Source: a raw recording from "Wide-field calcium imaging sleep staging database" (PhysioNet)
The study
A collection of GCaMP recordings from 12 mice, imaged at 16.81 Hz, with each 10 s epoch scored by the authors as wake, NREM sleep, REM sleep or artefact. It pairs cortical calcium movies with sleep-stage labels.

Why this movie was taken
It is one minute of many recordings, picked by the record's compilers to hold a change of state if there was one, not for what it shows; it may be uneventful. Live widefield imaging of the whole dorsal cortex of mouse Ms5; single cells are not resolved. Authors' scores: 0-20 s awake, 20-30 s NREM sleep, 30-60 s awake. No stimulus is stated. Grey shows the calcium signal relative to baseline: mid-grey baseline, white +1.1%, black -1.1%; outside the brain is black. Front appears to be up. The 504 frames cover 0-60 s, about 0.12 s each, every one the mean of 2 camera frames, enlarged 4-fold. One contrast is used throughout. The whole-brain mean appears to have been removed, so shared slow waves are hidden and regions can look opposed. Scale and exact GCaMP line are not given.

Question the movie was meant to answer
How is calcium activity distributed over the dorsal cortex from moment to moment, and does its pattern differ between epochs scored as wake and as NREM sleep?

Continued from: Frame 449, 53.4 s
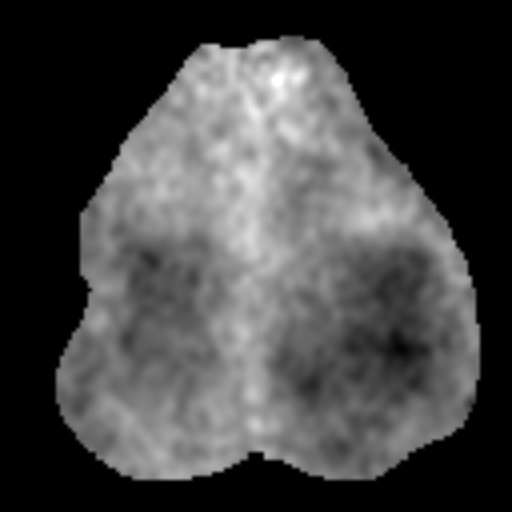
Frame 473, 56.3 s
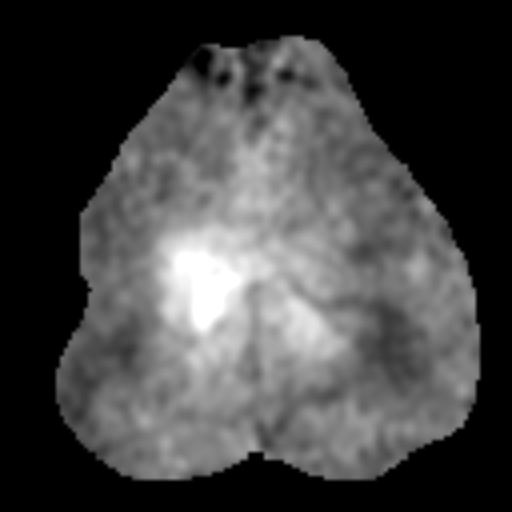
The awake cortex holds its sensorimotor lead for about two seconds, then passes it to medial somatosensory and parietal populations for a third strong burst. Motor activity is strongest on the left at 53.9 s, stands high on both sides by 54.4 s, and forms paired, more medial foci by 55.3 s. Right lateral cortex, probably barrel, secondary somatosensory or auditory, joins from about 55.1 s and peaks near 55.6 s without a left match, as it did near 38.5 s. Both leads fade by 55.8 s, with left medial cortex already slightly raised. By 56.2-56.3 s probable hindlimb or trunk and adjoining parietal areas are far above baseline, about 1% and much more on the left, while lateral motor areas fall. The return to the same places, still left-dominant, supports a recurring somatosensory event, perhaps body movement or an arousal pulse, with one-sided whisker or sound input possible just before; no behaviour is shown. The longer gap argues against a fixed rhythm.

Frontal veins, the sagittal sinus and parietal vessels darken before this burst, and the sinus lightens as the burst peaks, so their darkening isn't simply its consequence and motion explains this burst less well. Rising blood volume, motion or a hidden cortex-wide calcium rise could darken the vessels, and one again divides the right-hand patch.

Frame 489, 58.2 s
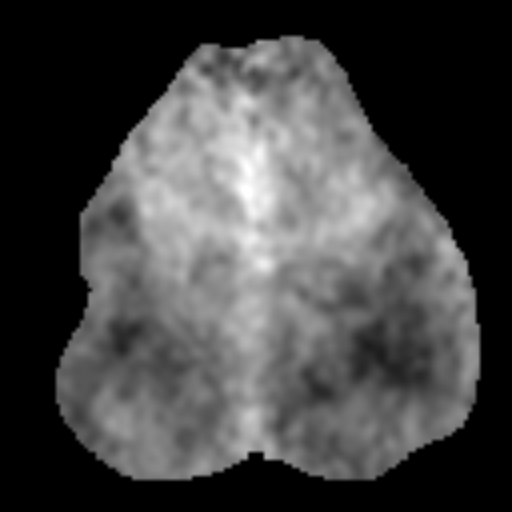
The awake cortex ends its third strong somatosensory burst quickly, then rebuilds the sensorimotor-over-posterior split. The paired medial patches lose most of their lead by 56.7 s and are hardly visible by 56.9 s, faster than after the first burst, which suggests a short volley of firing followed by calcium clearance; the left stays only slightly raised. Areas are then almost level, except for a right barrel and parietal low that outlasts the burst. From 57.6 s, motor and anterior somatosensory populations rise on both sides while posterior lows spread and deepen, most on the right. An anterior lead has followed each strong burst within about 1-3 s, but it also preceded the second and third and is the commonest awake arrangement. The bursts therefore look more like interruptions of that lead than the start of a fixed sequence; one movement or arousal event could still recruit both networks, but no behaviour is shown.

The sagittal sinus turns from dark to bright, first at the front by 56.9 s and further back by 57.6 s. Falling blood volume, brain motion or a hidden cortex-wide calcium fall could explain this, so the bright midline shouldn't be read as medial motor firing alone.

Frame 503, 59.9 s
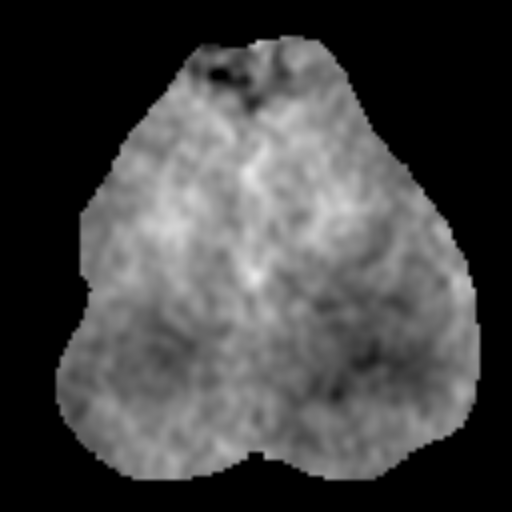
The awake cortex strengthens its sensorimotor-over-posterior split once more, then lets it fade as the minute ends. Motor and anterior somatosensory populations lead most broadly at 59.0 s, resolve into paired foci by 59.3-59.6 s, probably in limb cortex, and weaken by 59.9 s. The near-symmetry fits shared thalamic or callosal drive, but no behaviour is shown. This motor lead persists as the sagittal sinus loses its brightness by 59.3 s, so neural activity probably underlies it.

The posterior lows ease more slowly, and the right barrel, parietal and lateral visual low stays deeper. Dark vessels cross it from 59.0 to 59.6 s, so blood probably deepens it, while the dark notch spreading back from the frontal pole again suggests veins or motion.

Across the minute, awake-scored cortex held this split about 70% of the time, while in the NREM epoch sensorimotor cortex never clearly led and was usually well below posterior cortex. Because wake showed the reversal too, in several brief episodes, the pattern alone doesn't identify sleep here.

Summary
The mouse's dorsal cortex works as coupled regional networks: callosal fibres, corticocortical links and shared thalamic or arousal input probably pair the hemispheres, while local circuits let them differ. GCaMP pools calcium from many cells, and with the brain-wide mean removed it shows only which areas lead.

In awake-scored time, motor and anterior somatosensory populations usually led posterior ones (strongest near 19, 37.0, 46.8 and 54.4 s), with level intervals between. Frontal motor areas lost this lead within about 0.35 s near 20 s. Posterior cortex then led almost throughout the NREM-scored epoch: parietal and barrel areas first (21-25 s), then, switching within about 0.25 s near 25.2 s, visual cortex on both sides, in pulses at about 25.6, 26.6 and 27.7 s. The lead was gone by about 29.8 s. A weak anterior lead returned by 30.5 s and the strong one only at 35.9-37.0 s. The reversal appeared briefly in wake at 14.1-14.7, 40.6-42.3 and 52.1 s. Paired medial somatosensory and parietal populations burst at 43.5, 47.1 and 56.2 s, with a small echo at 52.1 s, and a right lateral focus appeared alone near 38-40 and 55.6 s. Vessels and probable brain motion contaminated the frontal pole, midline and parietal signals.

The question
The movie answers the question partly. Calcium activity is distributed as broad, largely symmetrical regional patterns that can switch within about 0.2 s yet be held for seconds. Sensorimotor cortex clearly led posterior cortex in about 70% of awake frames and in no NREM frame; posterior cortex clearly led in about 90% of NREM frames (21.0, 25.6, 27.7 s) and 8% of awake ones (14.4, 40.6, 52.1 s). A motor lead in wake agrees with other mouse imaging, which found motor cortex the most active region in wake but relatively uniform activity in NREM (PMC9653484). The difference here is not a signature of sleep. In another minute from this mouse (Ms5_fc8) both NREM-scored epochs kept the sensorimotor lead and one awake epoch was mostly reversed, although a minute from a second mouse (Ms3_fc7) shifted the way this one does. One 10 s NREM epoch cannot establish a pattern, epoch scores cannot time transitions, and mean removal hides the shared slow waves that would best separate the states.

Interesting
1. Paired medial somatosensory and parietal areas burst strongly three times, left-dominant, rising within about 0.2-0.3 s. The first two coincide with sagittal-sinus darkening, so motion may contribute; the third does not, which favours neural firing. The second and third interrupt an anterior lead that then returns, so they need not start a fixed sequence. I am fairly confident the bursts are real, not of their cause. Body video, pupil tracking and EMG, with motion-matched controls, would test it.

2. Within the NREM epoch the lead jumps from parietal and barrel to visual cortex, then pulses about once a second. These could be unequal slow waves on a slower arousal change; similar reversals in wake could be drowsiness or quiet wake. My confidence is high for the switch and low for its meaning. EEG, EMG and pupil scored at one-second resolution, with the mean restored, would separate these.

3. The sagittal sinus changes contrast around several events, sometimes beforehand (before 56.2 s) and sometimes for a single frame (2.5, 52.1 s). It may report arousal-linked blood volume, a hidden cortex-wide calcium change made visible by mean removal, or motion; the single-frame changes are too fast for blood volume to be likely. Comparing haemodynamic reflectance and calcium-independent fluorescence would distinguish them, since such fluorescence alone can change by about 1% at locomotion onset (PMC12119086).

